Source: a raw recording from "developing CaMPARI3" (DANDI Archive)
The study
CaMPARI is a fluorescent calcium sensor that violet light converts permanently from green to red while calcium is high. It also dims reversibly on binding calcium, so it can follow activity in real time, with the opposite sign to GCaMP. The authors expressed CaMPARI1 and candidate variants in mice with viral vectors and compared them by two-photon imaging of visual cortex.

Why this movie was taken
It is an activity recording of CaMPARI1 (local AAV injection; mouse C8, P60, sex unknown) in primary visual cortex, at 950 nm, after photoconversion. Stimuli, if any, are not recorded; depth and scale are not given. Left: fluorescence (active neurons get darker). Right: same area, fall below each pixel's 85th percentile in this clip, in noise units (1 black to 16 white), so a calcium rise lights up. The clip lasts 39.73 s: 150 frames, each averaging 8 raw frames (30 Hz), central 492x492 px, smoothed over 0.40 s and in space. The excerpt was chosen using the authors' traces, so it is not a random sample. Motion and bleaching are uncorrected; noise gives faint flickering mottle, and tissue movement, bleaching, stray light or vessel shadows can also show. The picture may be rotated or mirrored.

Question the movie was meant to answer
Does CaMPARI1 fluorescence change over time in this field, and if so where, when and for how long?

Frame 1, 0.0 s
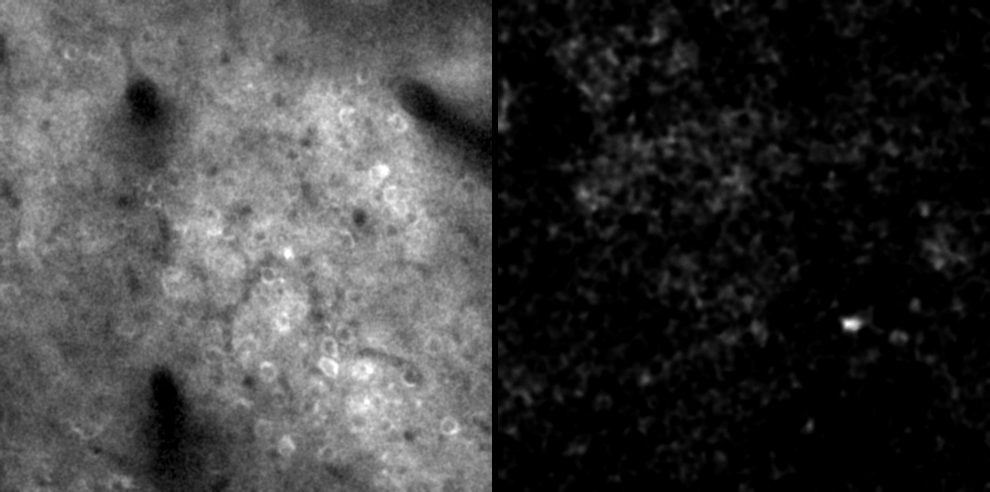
Neurons of mouse primary visual cortex are expressing CaMPARI1, a calmodulin-M13 sensor built on a photoconvertible fluorescent protein. Many cell bodies appear as thin rings because the sensor fills the cytoplasm and is largely kept out of the nucleus; a few brighter, filled bodies may be cells with heavy or nuclear expression. Between them, dendrites and axons too fine to resolve make a diffuse glowing neuropil, while blood vessels, which lack sensor and absorb light, leave dark shafts and shadows.

When a neuron fires, voltage-gated channels admit calcium, which binds the sensor and dims it; as pumps and exchangers clear the calcium, fluorescence should recover. Violet light has already been given, so the movie probes this reversible dimming in the unconverted sensor, asking which cells are active and for how long.

At the start, activity looks sparse. One compact site, about the size of a cell body, lies well below its own bright level, consistent with high calcium in one neuron. Its onset is unseen, so it may already be mid-event. A neighbouring rounded spot and a patch of neuropil show much weaker drops. The broad mottle elsewhere could be noise, slow drift or weak neuropil activity, and one frame cannot separate them.

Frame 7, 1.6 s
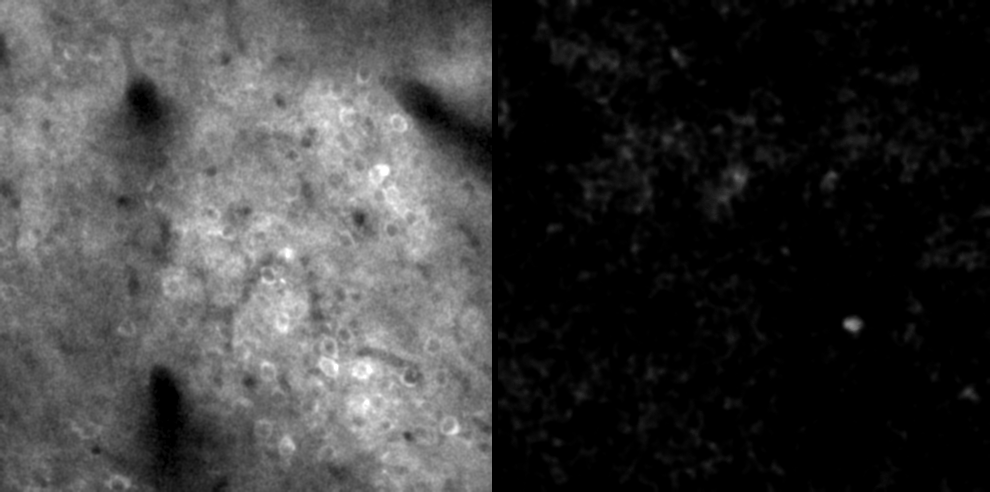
The neuron that was already dim at the start is probably clearing calcium. Its signal weakens steadily over 1.6 s without vanishing, as expected if pumps and exchangers lower calcium and CaMPARI1 releases it and re-brightens. The decay spans more than a second, which may reflect slow sensor unbinding, continued firing, or both. The site also rounds up as it fades, so slight tissue movement could contribute.

Meanwhile, a second site farther into the field gains a soft-edged focus with a fainter tail. It stands out from about 0.5 s, is clearest near 1.1 s and eases slightly by 1.6 s. Its blurred outline suggests active neuropil or a cell body just out of focus rather than a sharply focused soma. A small spot to one side of it also strengthens weakly.

The broad mottle thins across much of the field, so much of it was probably noise or slow drift, although a fading weak neuropil signal remains possible. Activity still looks sparse and not synchronized.

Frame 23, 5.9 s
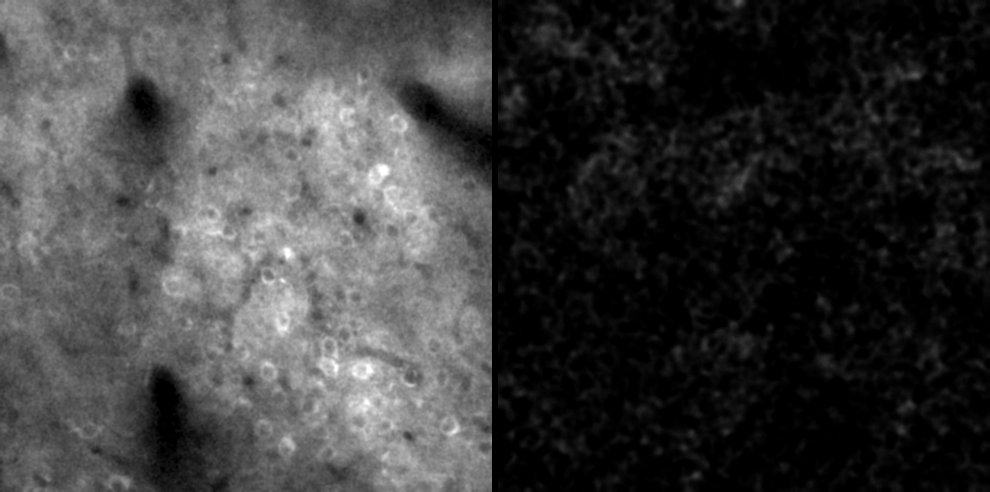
The active neuron finishes recovering: its calcium signal weakens through 2.4 s, is barely present at 2.9 s and is gone by 3.7 s. Pumps and exchangers have probably returned its calcium to near rest, letting CaMPARI1 release it and re-brighten. The smooth decline without a rebound fits the tail of one event with no large new burst, and its stable position makes tissue movement a less likely cause. The dimming lasted about 3 s from the clip's start, a minimum because onset was missed. The small spot beside the second site also disappears, by about 2.9 s.

The second site instead lingers as a weak, ragged patch with no clear end. That fits diffuse neuropil better than a single soma, though slow drift could also produce it.

From about 4.5 s, faint mottle returns, becoming widespread by 5.9 s. No cell-shaped event stands out within it. Weak shared neuropil activity is possible, but a small brightness change or tissue movement could look the same.

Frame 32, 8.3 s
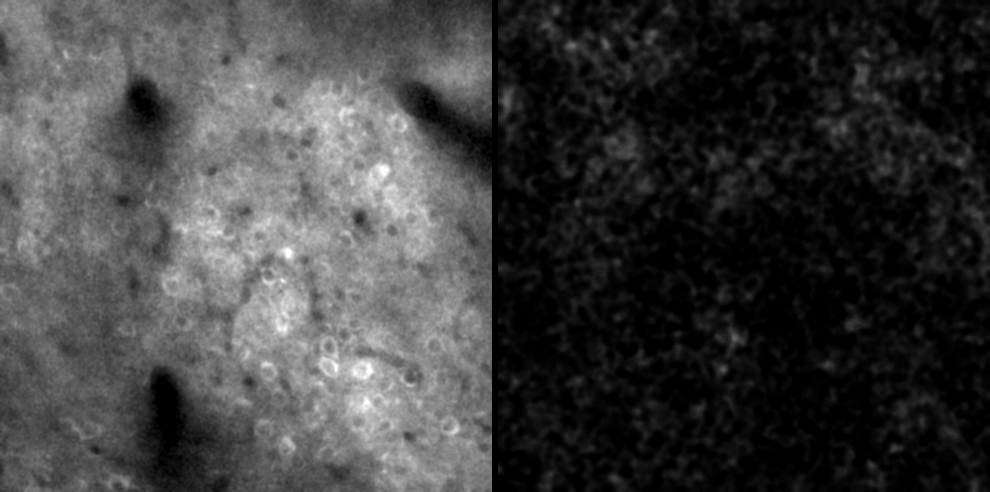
The neurons in this plane show no new clear calcium event: no cell-body-shaped dimming stands out through 8.3 s. Only the site that was active at the start sinks again, by roughly 6%. That could be low-rate firing, but it is too shallow and gradual to call an event.

The neuropil keeps a weak, ragged dimming in a broad band across one half of the field. It strengthens slightly around 6.4-6.9 s, then shifts and spreads without a sharp onset or decay, and the patch at the second site blurs into it. The band lasts over 2 s, so it is probably not noise alone; shared low-level input to dendrites and axons could produce it.

The cells keep their positions and contrast while it spreads, so tissue movement is a poor explanation. A slow change in laser light or in absorption by blood remains possible, because the sensor alone cannot separate these from weak calcium. Two faint foci emerge from about 7.5 s, one beside a vessel shadow and one at the edge of a bright neuropil patch; neither is convincing activity.

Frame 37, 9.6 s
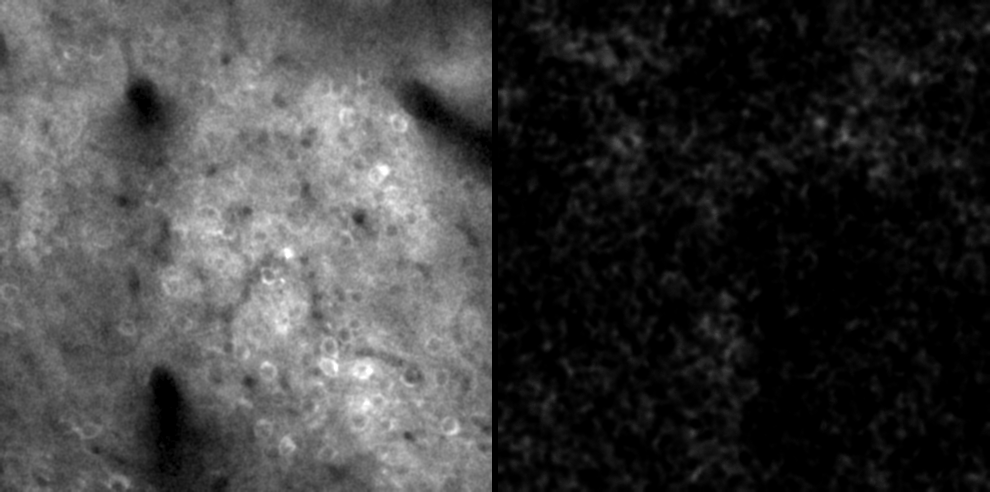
The neuropil appears to recover towards its bright level across much of the field, most clearly among the brightly labelled cells away from the band, where little dimming is left by 9.6 s. This would fit shared low-level calcium being cleared and CaMPARI1 re-brightening. A slow change in illumination or blood absorption could look the same, but the cells neither shift nor lose contrast, so movement is less likely.

The band itself thins more slowly. Within it, two small foci near ring-shaped cells hold their positions from about 8.5 s and stand out more by 9.3-9.6 s, mainly because their surroundings fade. Persisting over a second makes pure noise less likely. They may be weakly active somata or dendrites, but they stay faint, and no ring dims as a whole.

Of the two earlier foci, the one beside the vessel fades, while the one at the neuropil edge spreads into a loose patch, which fits diffuse signal better than one neuron. Another spot beyond the brightly filled cell is visible briefly around 8.8 s, a drop of only a few per cent and too weak to call an event.

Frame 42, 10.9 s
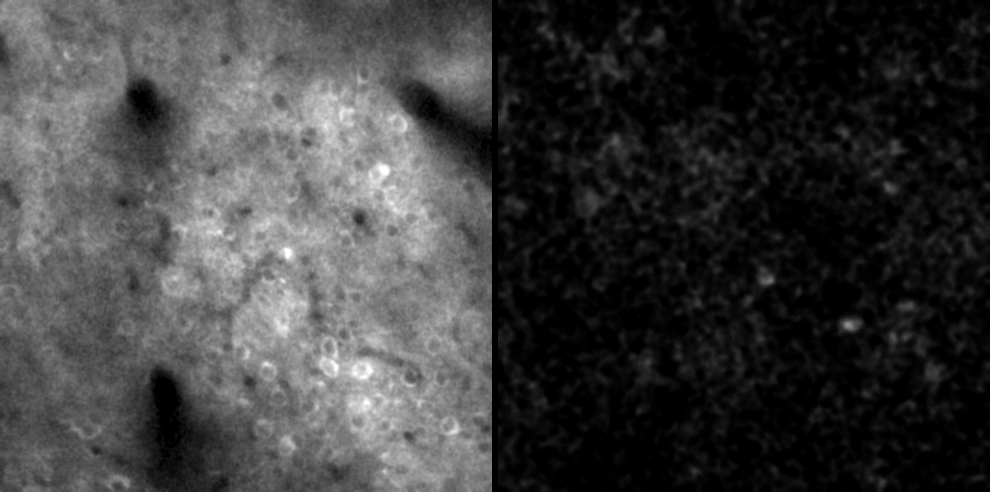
The neuron that was active at the start begins a second calcium rise. The compact focus is at the same place, among the ring-shaped cells near the brightest somata; it is faint at 10.4 s and strengthens through 10.7 and 10.9 s. This build-up would fit repeated spikes adding calcium faster than pumps clear it, although slow calcium binding by the sensor would also smooth the onset.

A second cell joins within half a second. The ring-shaped cell at the tip of the rounded neuropil patch dims from about 10.4 s, by about 6% at 10.9 s, and its ring loses contrast, as expected when calcium-bound CaMPARI1 darkens the cytoplasm. The tissue does not shift or blur at that moment, so movement is an unlikely cause. Weaker spots appear beside a brightly filled cell and in nearby neuropil at the same time.

Such near-coincident onsets suggest shared drive to a few cells, though one coincidence could be chance. Weak mottle returns to the recovered region, and the two earlier foci in the band fade.

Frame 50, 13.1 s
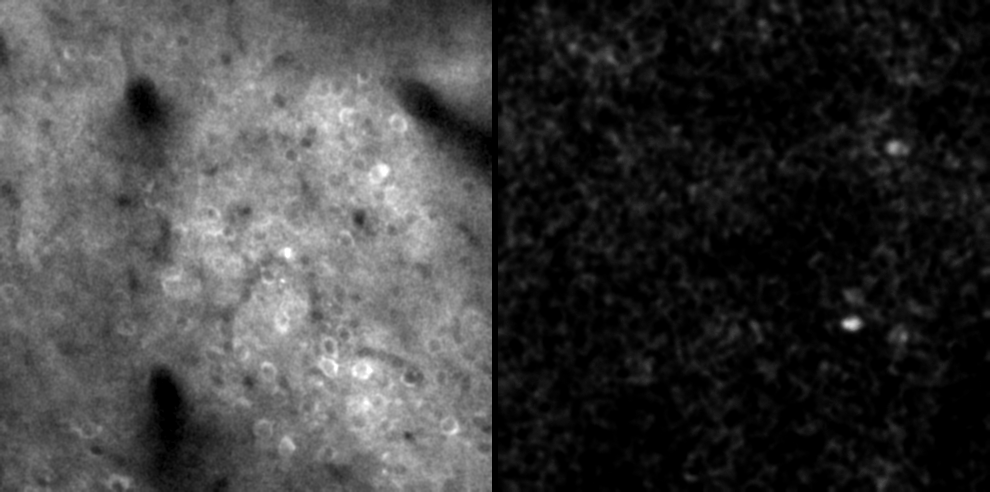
The recurrent neuron among the ring-shaped cells is in a real calcium event. Its fluorescence falls from 10.9 s to about 17% below its bright level at 12.5 s, and eases only slightly by 13.1 s. It holds its place and outline while the surrounding cells keep their position and contrast, which argues against movement. A rise over about 2 s suggests spikes repeatedly adding calcium, though slow sensor kinetics could stretch a shorter burst. Clearance has barely begun.

A second site joins almost at once between the brightly filled cell and the vessel: it is falling by 10.9 s, reaches about 10% at 11.7 s, then stays dim and slightly broader through 13.1 s. Its compact shape suggests another soma or a cluster of processes.

The ring-shaped cell at the tip of the rounded neuropil patch bottoms near 11.2 s at about 7% and is fading by 12.8 s, while its ring regains contrast; this fits a brief weak event. The sites thus start within about half a second of each other but peak and fade differently. That suggests shared input reaching several cells, each responding for its own time. Two weak spots near the strongest site appear late, too faint to call.

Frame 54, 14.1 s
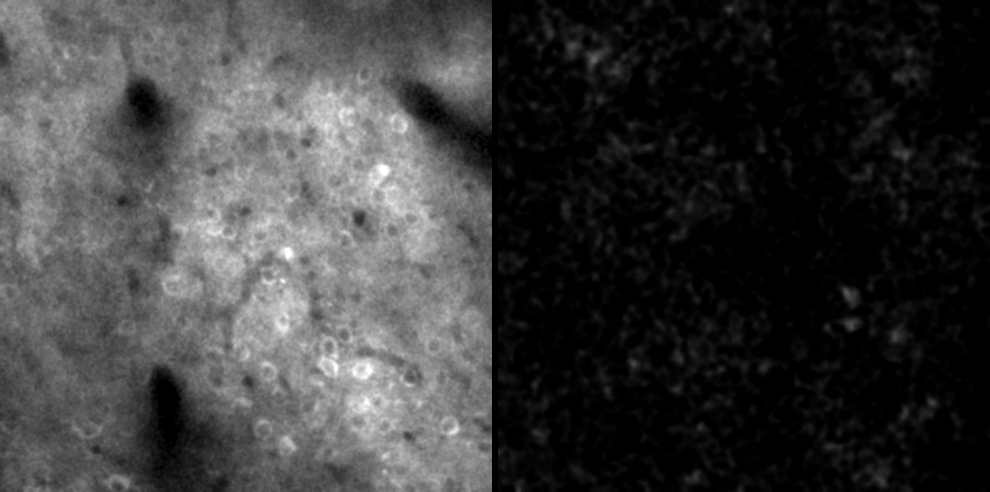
The two active sites are now clearing calcium together. The recurrent site among the ring-shaped cells loses dimming at each step from 13.1 s, and the one between the brightly filled cell and the vessel does the same; by 14.1 s each keeps about 40% of its greatest fall in fluorescence. Pumps and exchangers are probably outpacing entry as firing stops, letting CaMPARI1 re-brighten. The sensor itself is slow: purified CaMPARI1 releases calcium at 0.29 per second, a half-time near 2.4 s [PMC6202339]. The visible fall may therefore lag the true drop in calcium.

Onset, peak and much of the decay are now seen at fixed positions. Both events spend about 3 s below half depth, over almost the same interval, so shared input is a plausible cause. The surrounding mottle also thins, but the decline remains when each site is compared with its surroundings, so a general brightening explains little of it.

One of the late weak spots, just beside the recurrent site, strengthens to about 13.9 s and outlasts its neighbour's steep decline. That separate timing suggests another cell or process with a weak calcium rise. The other spot simply fades.

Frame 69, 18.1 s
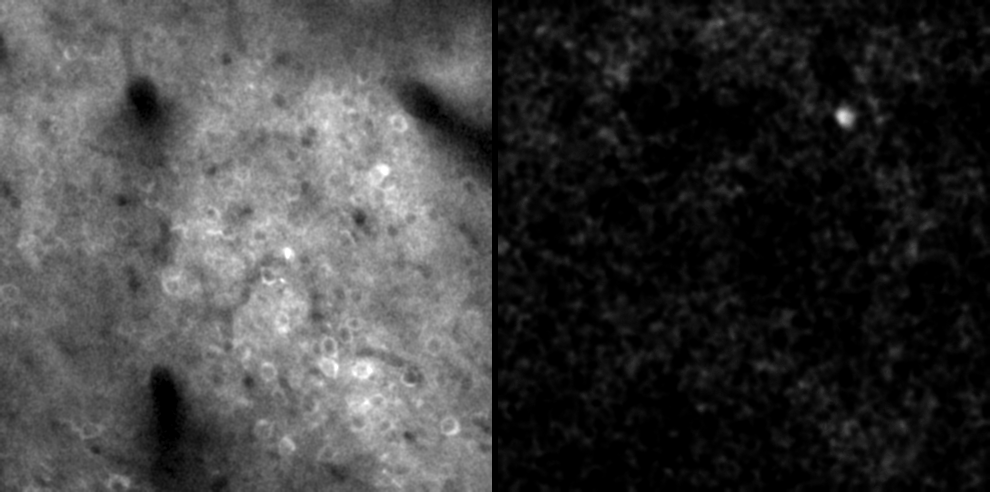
A neuron near the large vessel starts a strong calcium event. Its soma shows no dimming at 16.8 s, is clearly dim by 17.6 s and is deeper still at 18.1 s, about 11% below its bright level. The change falls on a ring-shaped cell body that was distinct at 14.1 s and has now sunk into the surrounding neuropil, while a neighbouring ring keeps its contrast. That local loss fits calcium-bound CaMPARI1 throughout one soma, probably driven by a spike burst, better than depth movement. The rise takes about a second or less, faster than the earlier event among the ring-shaped cells, and no recovery has begun.

At that earlier active site, the last traces are nearly gone by 14.9 s and absent by 16.0 s, so clearance there appears complete.

Between these events almost the whole field sits near its bright level, then weak mottle returns everywhere by 17.6 s as the labelled tissue dims by about 3%. The cells do not move or blur with it. A common fluctuation in neuropil calcium is possible, and so is a change in laser light or blood absorption.

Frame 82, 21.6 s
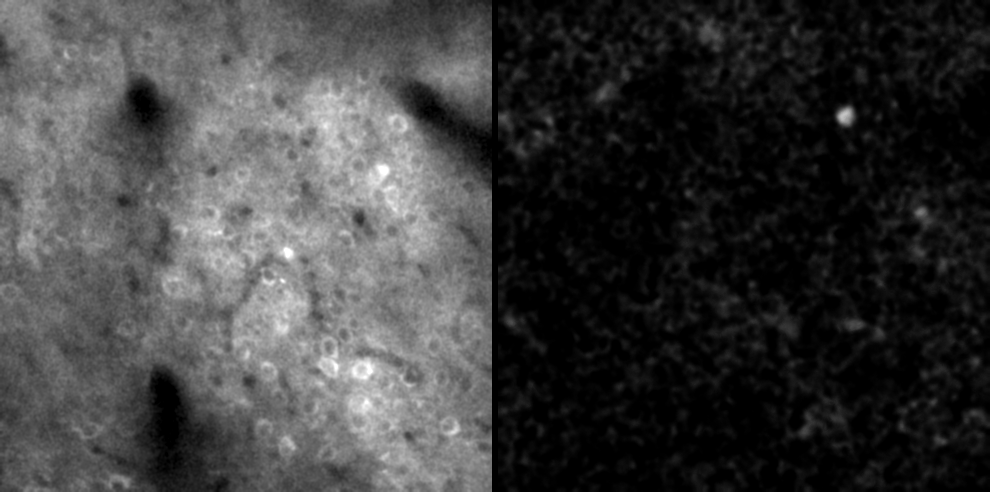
The neuron near the large vessel keeps its calcium high for about 4 s, far longer than its rapid rise. Its dimming holds near 12% from 18.7 s, dips slightly around 19.2-19.7 s, deepens to about 16% at 20.5 s and eases clearly by 21.6 s. A second group of spikes probably added calcium before the first load was cleared; slow sensor unbinding alone could prolong a response but would not deepen it. Because the change stays confined to one soma, movement is an unlikely main cause.

Two weaker sites lie beyond the brightly filled cell. One is compact, peaks near 19.2 s at about 8% and falls only part of the way by 21.6 s; its neighbour begins diffuse and tightens into a small focus that is clearest near 21.3 s. Their different timing suggests separate weak calcium signals in cells or processes.

The recurrent site near the ring-shaped cells also stirs again. Its flattened focus lies where the earlier two events occurred, grows from about 18.7 s to roughly 9% at 20.5-20.8 s, then weakens slightly. Rings elsewhere keep their contrast, so a weak third calcium rise in the same cell or process is likelier than a depth shift.

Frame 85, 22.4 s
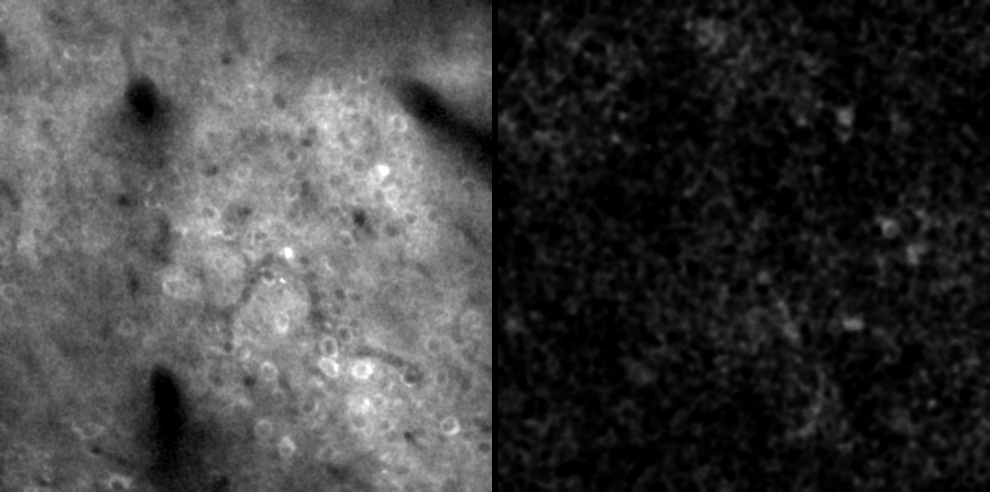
The neuron near the large vessel is clearing its calcium, but has not finished. Its dimming falls from about two thirds of its greatest depth at 21.6 s to about 40% at 22.4 s, probably because firing stopped and pumps and exchangers outpaced entry. Mottle increases across the field meanwhile, so a general brightening cannot explain the recovery. This pace is no slower than CaMPARI1's own calcium release, which has a half-time near 2.4 s in purified protein [PMC6202339]. The sensor therefore probably sets much of the visible decay, and how abruptly firing ended cannot be read from it.

Beyond the brightly filled cell, the small focus fades while two roughly soma-sized neighbours strengthen by 22.1-22.4 s. One is a new drop of about 8%; the other is the site that peaked near 19.2 s, returning at the same place. Cells keep their position and contrast, so weak calcium signals are likelier than a depth shift. The neuropil of the rounded patch also begins to dim, including a streak along its edge, which could be dendrites or axons receiving input.

The recurrent site near the ring-shaped cells becomes compact and slightly stronger, reversing its brief decline.

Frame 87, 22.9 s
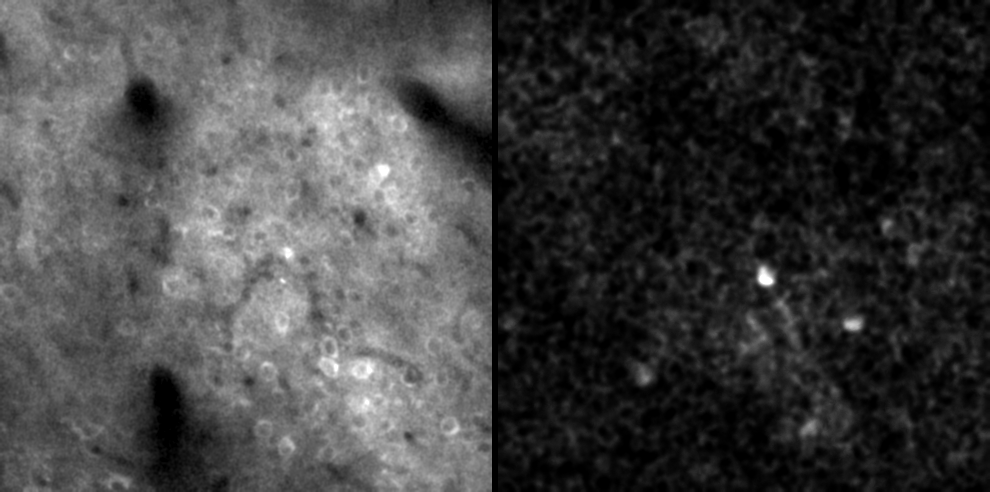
Several separate sites begin calcium rises together. The small ring-shaped cell at the tip of the rounded neuropil patch, weakly active near 11 s, rises fastest: its fluorescence is about 5% down at 22.4 s and 15% down by 22.9 s, the strongest signal in the field. The ring there sinks into the neuropil while a bright speck right beside it and the filled cell nearby persist, as expected if a spike burst loads one soma with calcium.

The recurrent site near the ring-shaped cells deepens over the same half second, from about 8% to 12%, without moving. Weak foci firm up beside the elongated vessel shadow and among the lower rings, and streaks along and inside the patch grow as its neuropil dims by a few per cent. Near-simultaneous onsets in cells and neuropil suggest shared input, although the chemistry and source of that input are not visible.

The tissue shows no lateral shift or loss of overall contrast at this moment, so depth movement is a poor explanation for so sharp a local drop. The two sites beyond the brightly filled cell stop growing, and the neuron near the large vessel keeps recovering.

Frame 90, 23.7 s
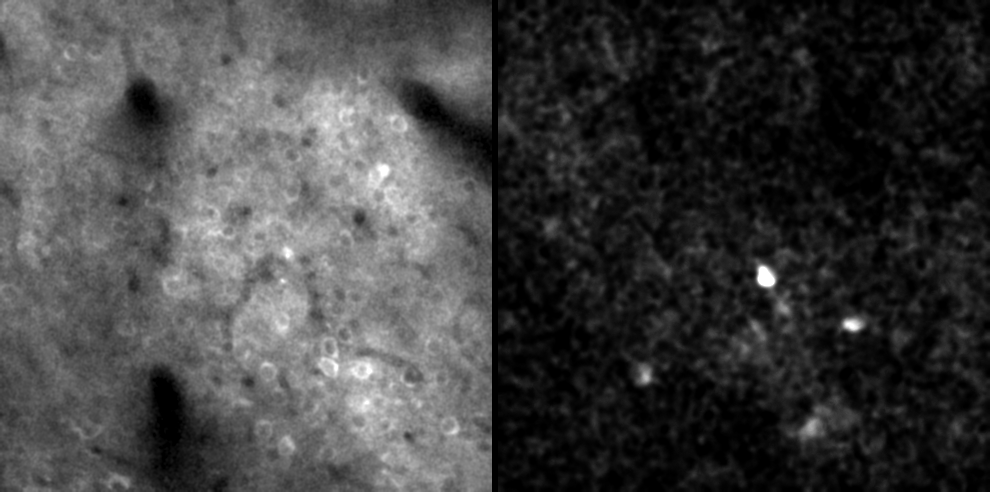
The small cell at the tip of the rounded neuropil patch is still gaining calcium signal. The dimming map reaches its display ceiling from about 23.2 s and hides the change, but the fluorescence itself keeps falling, from 15% below its bright level at 22.9 s to about 22% at 23.5-23.7 s. Spikes are probably still adding calcium faster than it is cleared, although slow binding and release by the sensor could prolong the build-up. The streaks along the patch shrink and weaken meanwhile, yet this site does not recover with them, and its position is fixed, so movement is an unlikely main cause.

The recurrent site near the ring-shaped cells also strengthens, to about 15%, on a slower time course. The focus beside the elongated vessel deepens to about 12%, and the one among the lower rings brightens within a loose patch. Rising alongside the two strong sites, with no measurable shift of the tissue, they are more likely weak calcium signals than edge movement, though cells cannot be outlined at either. The two sites beyond the brightly filled cell fade.

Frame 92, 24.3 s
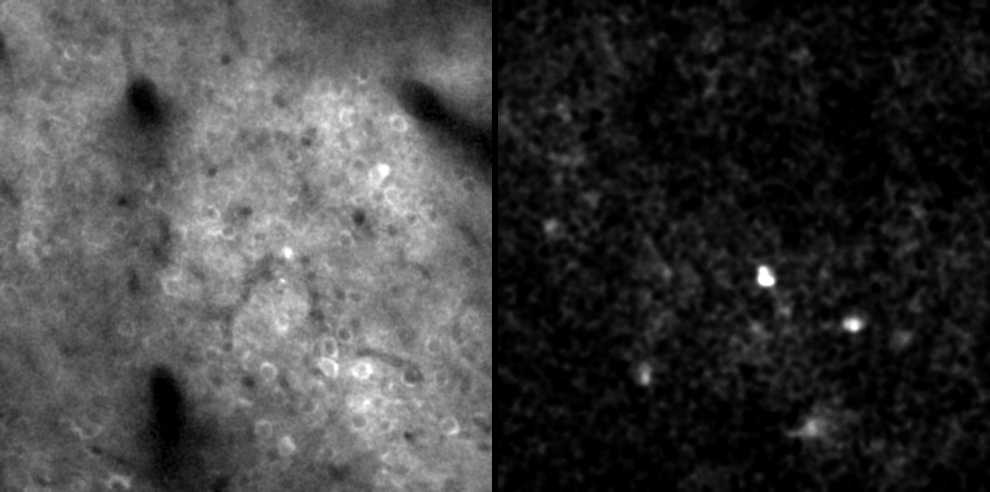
The small cell at the tip of the rounded neuropil patch has passed its peak. Its dimming map stays at the display's ceiling, with only one end pinching in, but the fluorescence beneath it has begun to recover, from about 22% below its bright level at 23.7 s to about 19% at 24.3 s. Calcium entry has probably slowed enough for clearance to overtake it. The turnover comes within a second of the steep rise, so this looks like one peaked response rather than a long plateau of steady firing.

The recurrent site near the ring-shaped cells is still deepening slightly, to about 16%, and becomes rounder, more like a compact soma or process than an elongated dendrite. The two strong sites therefore started together but turn at different times.

The weaker sites diverge little: the focus among the lower rings loses some of its core and gains a short tail, and the one beside the elongated vessel narrows slightly. A faint, soft spot farther beyond the recurrent site firms up marginally, too weak to call activity.

